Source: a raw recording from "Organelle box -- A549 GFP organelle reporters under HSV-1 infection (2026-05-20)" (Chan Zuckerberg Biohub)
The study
Live human A549 lung adenocarcinoma cells, each well carrying one GFP-tagged organelle marker, are left uninfected or given mCherry-tagged herpes simplex virus 1 (HSV-1) at MOI 3 and imaged on a spinning-disk confocal every 3 h.

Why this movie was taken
It is one of 14 infected fields (well C4) filmed with the early-endosome marker EEA1; 9 uninfected fields (well D4) are the control. Fields of one well may overlap and are not independent replicates. Four panels show the same field: top left, GFP-EEA1 (maximum projection, which may not span the cells' whole depth); top right, label-free phase reconstructed from brightfield, one plane; bottom left, viral mCherry, which reports infected cells by filling them, one plane; bottom right, Hoechst (DNA), one plane. Scale 0.349 µm per pixel of the 1196-pixel movie. Only 3 frames, at 0, 3 and 6 h after virus was added; later frames had no cells in focus and were cut. Cells can move, divide or detach unseen between frames. Fluorescence is shown with gamma 0.7 and fixed contrast; the brightest parts can saturate. Bleaching, drift and focus are not corrected. The field was not chosen for what it shows and may be uneventful.

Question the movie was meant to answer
Do the EEA1 signal, cell shape, nuclei or viral mCherry change over the first 6 h after virus is added, and if so, when and in which cells?

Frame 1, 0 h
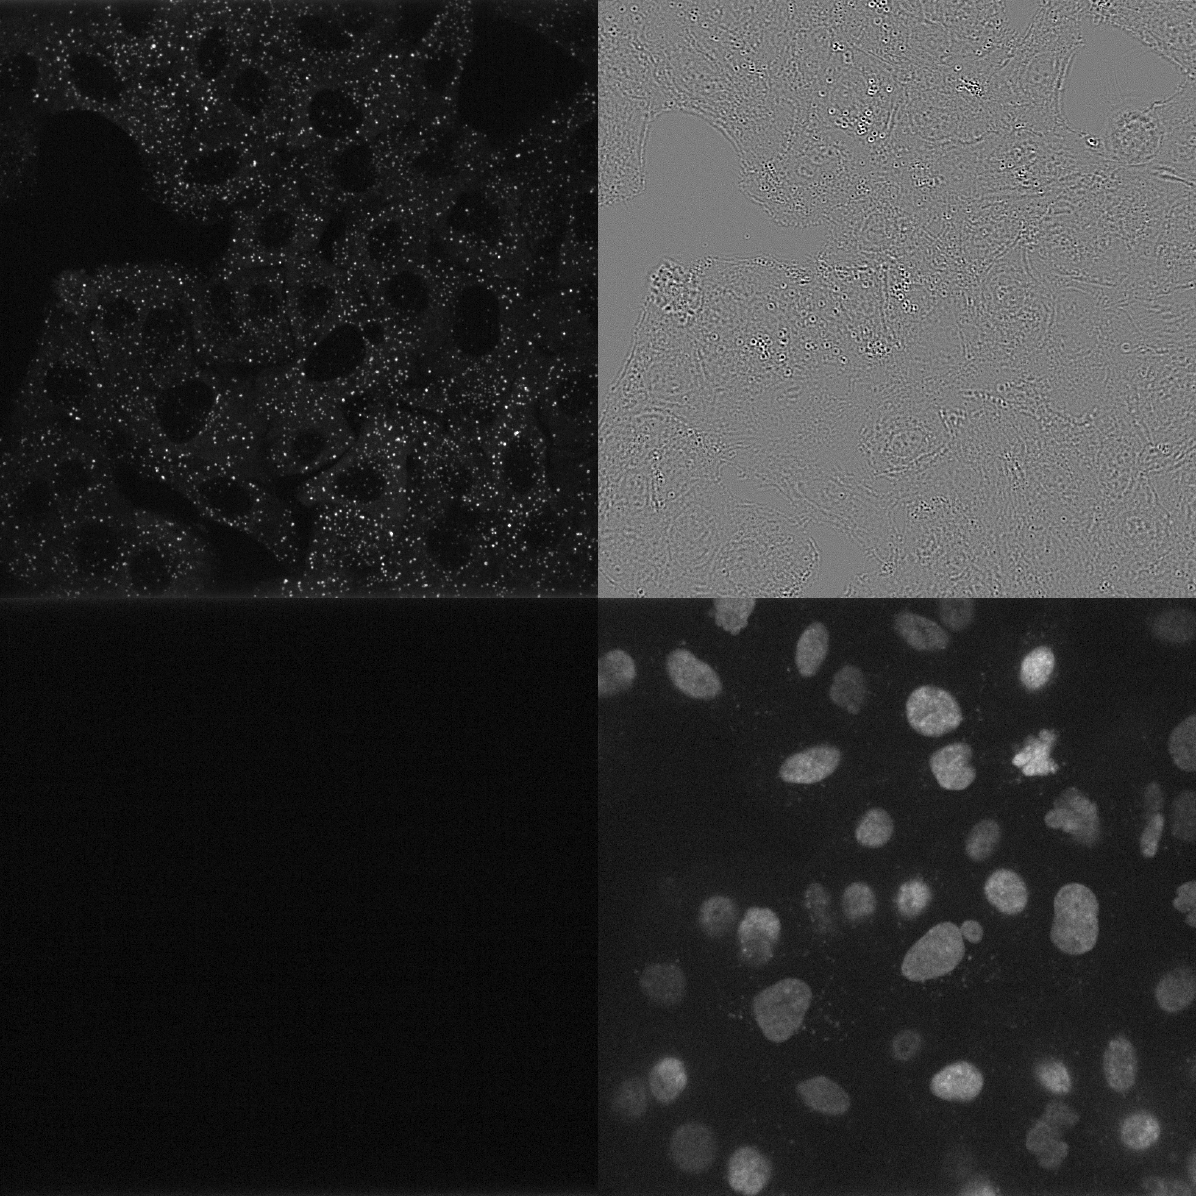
These A549 cells, an epithelial line from lung adenocarcinoma, form a spread sheet broken by cell-free gaps, and they are sorting what they take up through early endosomes. EEA1 is a cytosolic tether that binds Rab5 and the lipid PI3P on early endosomes and helps them dock and fuse. Here GFP-EEA1 marks many small, separate puncta, about 7 per 100 µm² of cell, over a faint, probably cytosolic haze and leaves the nuclei dark, as expected of a working endosomal network. They are smaller and fainter than in uninfected wells at the same time; this frame is softer in nuclei and phase too, so the difference is probably not biological. Puncta density and brightness already differ between cells.

The experiment asks whether HSV-1 disturbs this system. In other work the virus enters by fusion at the plasma membrane or after endocytosis, depending on cell type (PMC3192061), then delivers its DNA to the nucleus. mCherry must be made by the infected cell, so its absence at 0 h means no detectable expression, not that no virus has bound.

Most nuclei are smooth ovals, but several are lobed, one has a small DNA body beside it (probably a micronucleus), and one is bright and jagged, either misshapen or condensing. Phase shows mostly flat cells, a rounded one by the upper-right gap and a compact, granular one perched on the sheet edge at the left gap. With virus only just added, these irregularities are probably pre-existing; lobed nuclei are common in uninfected wells too.

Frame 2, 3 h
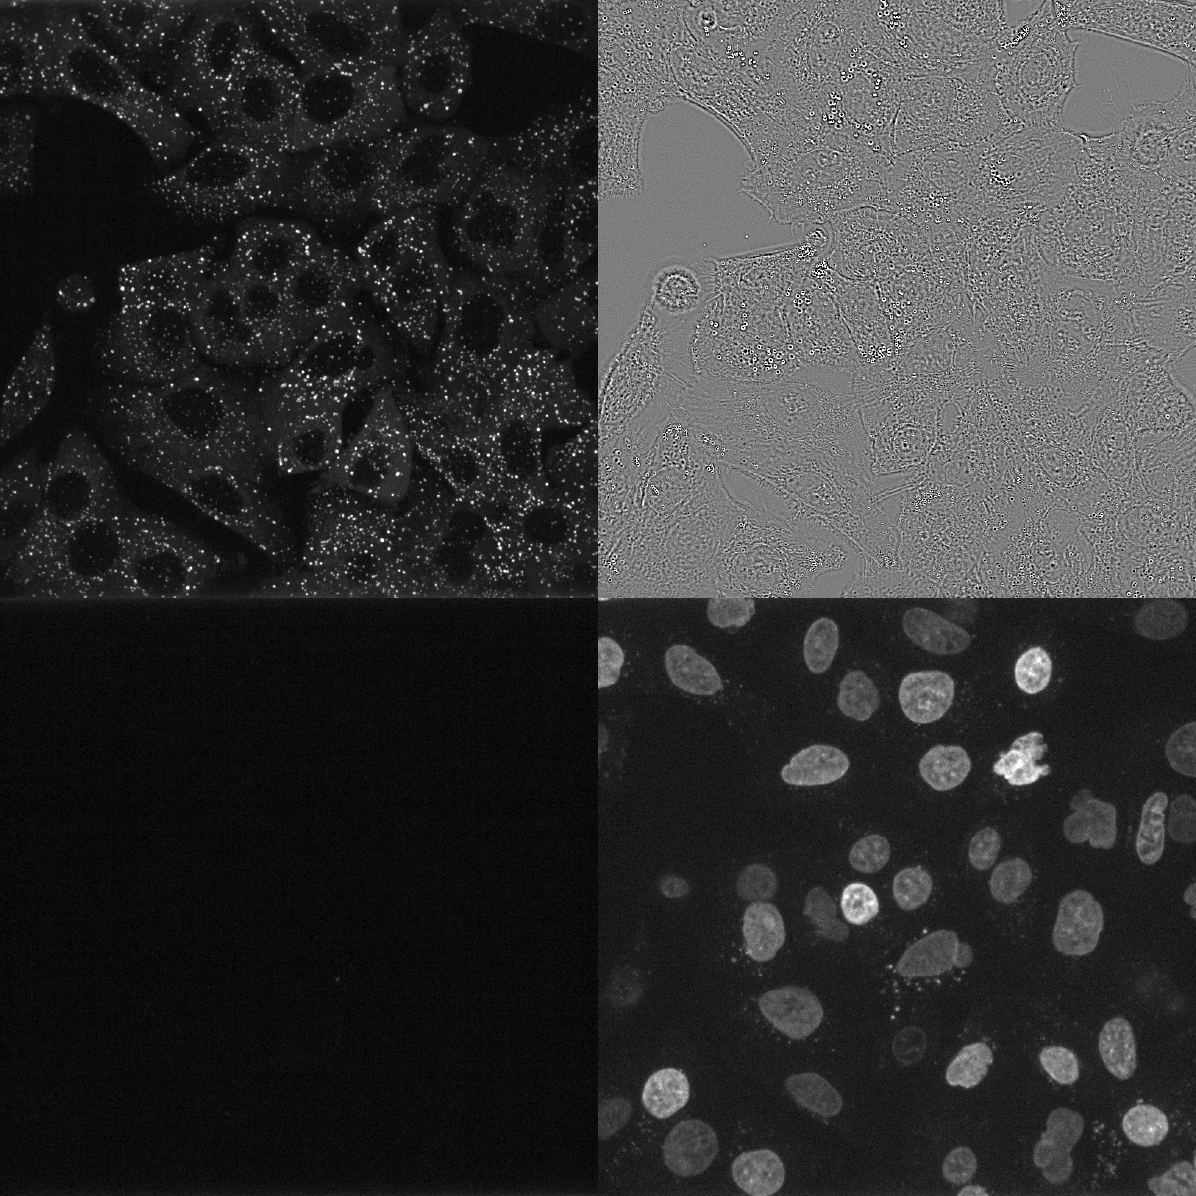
By 3 h one cell is probably already making the viral reporter. mCherry just above background fills the outline of a single compact cell near the centre of the sheet, where none was detectable at 0 h, and the rest of the field stays dark apart from a few specks. The signal is close to the detection limit, but other fields of this well show clearer positive cells at the same time. In other work HSV-1 gene expression starts unevenly from cell to cell (PMC5676043). This cell's nucleus, faintly ring-like at 0 h, now has a dim interior inside a thin Hoechst rim, though rims almost as strong occur in uninfected nuclei.

The early endosomes look larger and brighter but are no sparser: GFP-EEA1 still marks about 7 puncta per 100 µm², while their mean detected area rises from 1.6 to 2.0 µm². Uninfected wells hold 1.9 to 2.1 µm² over the first 6 h, so the puncta have come up to the control range rather than departed from it. Sharper focus, evident in nuclei and phase, probably explains much of this; endosome fusion or more EEA1 recruitment is possible but not needed.

The sheet has not lost area, but cells are drawing apart along their borders. A strip has opened beside an elongated cell at the left gap, crossed by retraction fibres, which leaves the compact cell at its tip standing as an isolated sphere. The cell rounded by the upper-right gap has probably flattened onto the sheet edge. Most nuclei keep their shape and place. The jagged nucleus persists, favouring a stable deformity over mitotic condensation. Hoechst specks beside some nuclei are clearer, perhaps dye in lysosomes or mitochondrial DNA.

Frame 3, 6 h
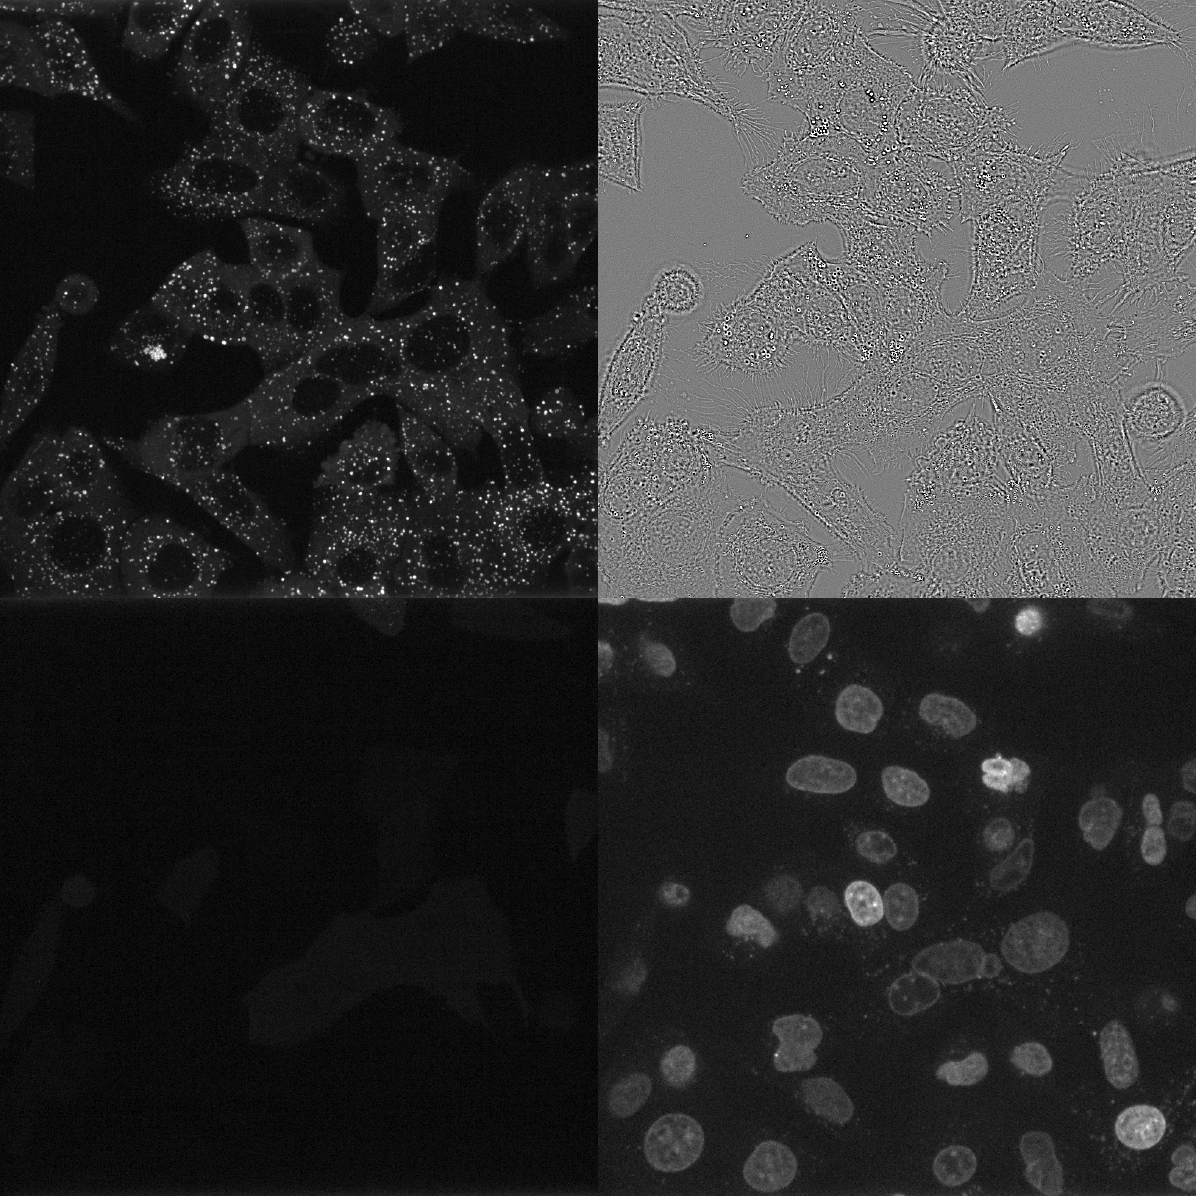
By 6 h many more cells are expressing viral genes: faint mCherry fills a central group, the rounded cell at the left gap with its elongated neighbour, the newly rounded cell at the right, and several others, brightest at the upper and right edges. Most cells remain undetected and may simply lag.

In the central group one nucleus is now a clear Hoechst-marked rim around a dim interior, its neighbour is rimmed more weakly, and the third is mainly dimmer. Some fainter positive cells above have rimmed nuclei too. In other work HSV-1 replication compartments coalesce around 4 h in Vero cells as host chromatin moves to the nuclear periphery (PMC6832731), which probably contributes here. The clearest nucleus is apparently that of the cell with traces of mCherry at 3 h. One rimmed nucleus lies in a cell without detectable mCherry, so the two signs do not match one to one.

The sheet is pulling apart: cells cover about 64% of the field, down from 82%, gaps widen, and cells narrow and trail retraction fibres. Uninfected fields keep or gain cover over the same hours, while other infected fields also lose it, so general culture stress is an unlikely explanation. Cells without detectable mCherry retract too, so early infection below detection, paracrine effects or a difference between the wells remain possible.

Early endosomes persist as scattered puncta, with similar density and size in mCherry-positive and undetected cells. One cell by the left gap gathers EEA1 into a bright juxtanuclear cluster, but has no detectable mCherry, so infection cannot be assigned as the cause.

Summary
A549 cells sort what they take up through early endosomes, which EEA1 helps dock and fuse. At 0 h, GFP-EEA1 marked many fine puncta across the cytoplasm of a spread, gapped sheet. By 3 h the puncta looked bolder but no sparser; their size rose only to that seen in uninfected fields, so sharper focus probably explains much of it. One compact central cell probably already carried a trace of viral mCherry, and retraction fibres had appeared beside the left gap.

By 6 h, mCherry was visible in a central group, two cells at the left gap, a rounded cell at the right and several others. In the central group one nucleus was strongly rim-stained, another weakly, and a third dimmer, probably partly because viral replication compartments displaced host chromatin, as known from other work (PMC6832731). Cells pulled apart, narrowed and left retraction fibres, whether or not mCherry was detectable. Early endosomes remained scattered in mCherry-positive cells.

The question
The movie answers this partly. Viral mCherry is undetected at 0 h, near the detection limit in probably one cell at 3 h, and faint in a minority of cells at 6 h. Cell borders loosen by 3 h without loss of cover, then cover falls from 82% to 64% of the field by 6 h, in cells with and without detectable mCherry. Three uninfected fields keep or gain cover and two other infected fields lose it, so the retraction goes with the infected well, although one well of each kind cannot exclude a well effect. Some nuclei become rim-stained, most convincingly in the central positive group, while many stay similar. EEA1 shows no convincing change: puncta enlarge from 1.6 to 2.0 µm² at 3 h, but uninfected puncta measure 1.9 to 2.1 µm² over the same 6 h, and at 6 h density and size do not separate positive from undetected cells.

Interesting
1. The central mCherry-positive cells have probably fused. At 3 h they had separate outlines and only one carried detectable mCherry; by 6 h three large nuclei have drawn closer, from about 32 and 52 µm between neighbours to 17 and 31 µm, within one area of nearly uniform mCherry. The signal drops sharply to background where that area meets an undetected neighbour, so borders that remain are visible. Confidence is moderate, since separately infected cells could match by chance, and clinical HSV-1 isolates rarely form syncytia (PMC13556964). A membrane dye, or mixing cells with two cytosolic labels, would test it.

2. The left-margin cell with juxtanuclear EEA1 also has an indented, irregular nucleus at 6 h that was a smooth oval at 3 h. Endosomes may be collapsing toward the centrosome as the cell retracts. The cluster is clear, its cause unknown; a smaller cluster in another field of this well at 0 h suggests that infection is not required. Imaging microtubules, centrosomes and an early viral protein such as ICP4 would help.

3. The nucleus with the strongest rim in the positive group apparently belongs to the cell that first showed mCherry at 3 h. It looked faintly ring-like at 0 h; between 3 and 6 h its rim strengthens beyond any measured in the uninfected fields and its area roughly doubles, from about 140 to 290 µm². That fits an early-infected cell ahead of its neighbours, although the 0 h hint leaves some pre-existing structure or focal-plane effect possible, and its identity across 3 h is inferred. Hoechst z-stacks with ICP8 staining would separate replication compartments from pre-existing structure.

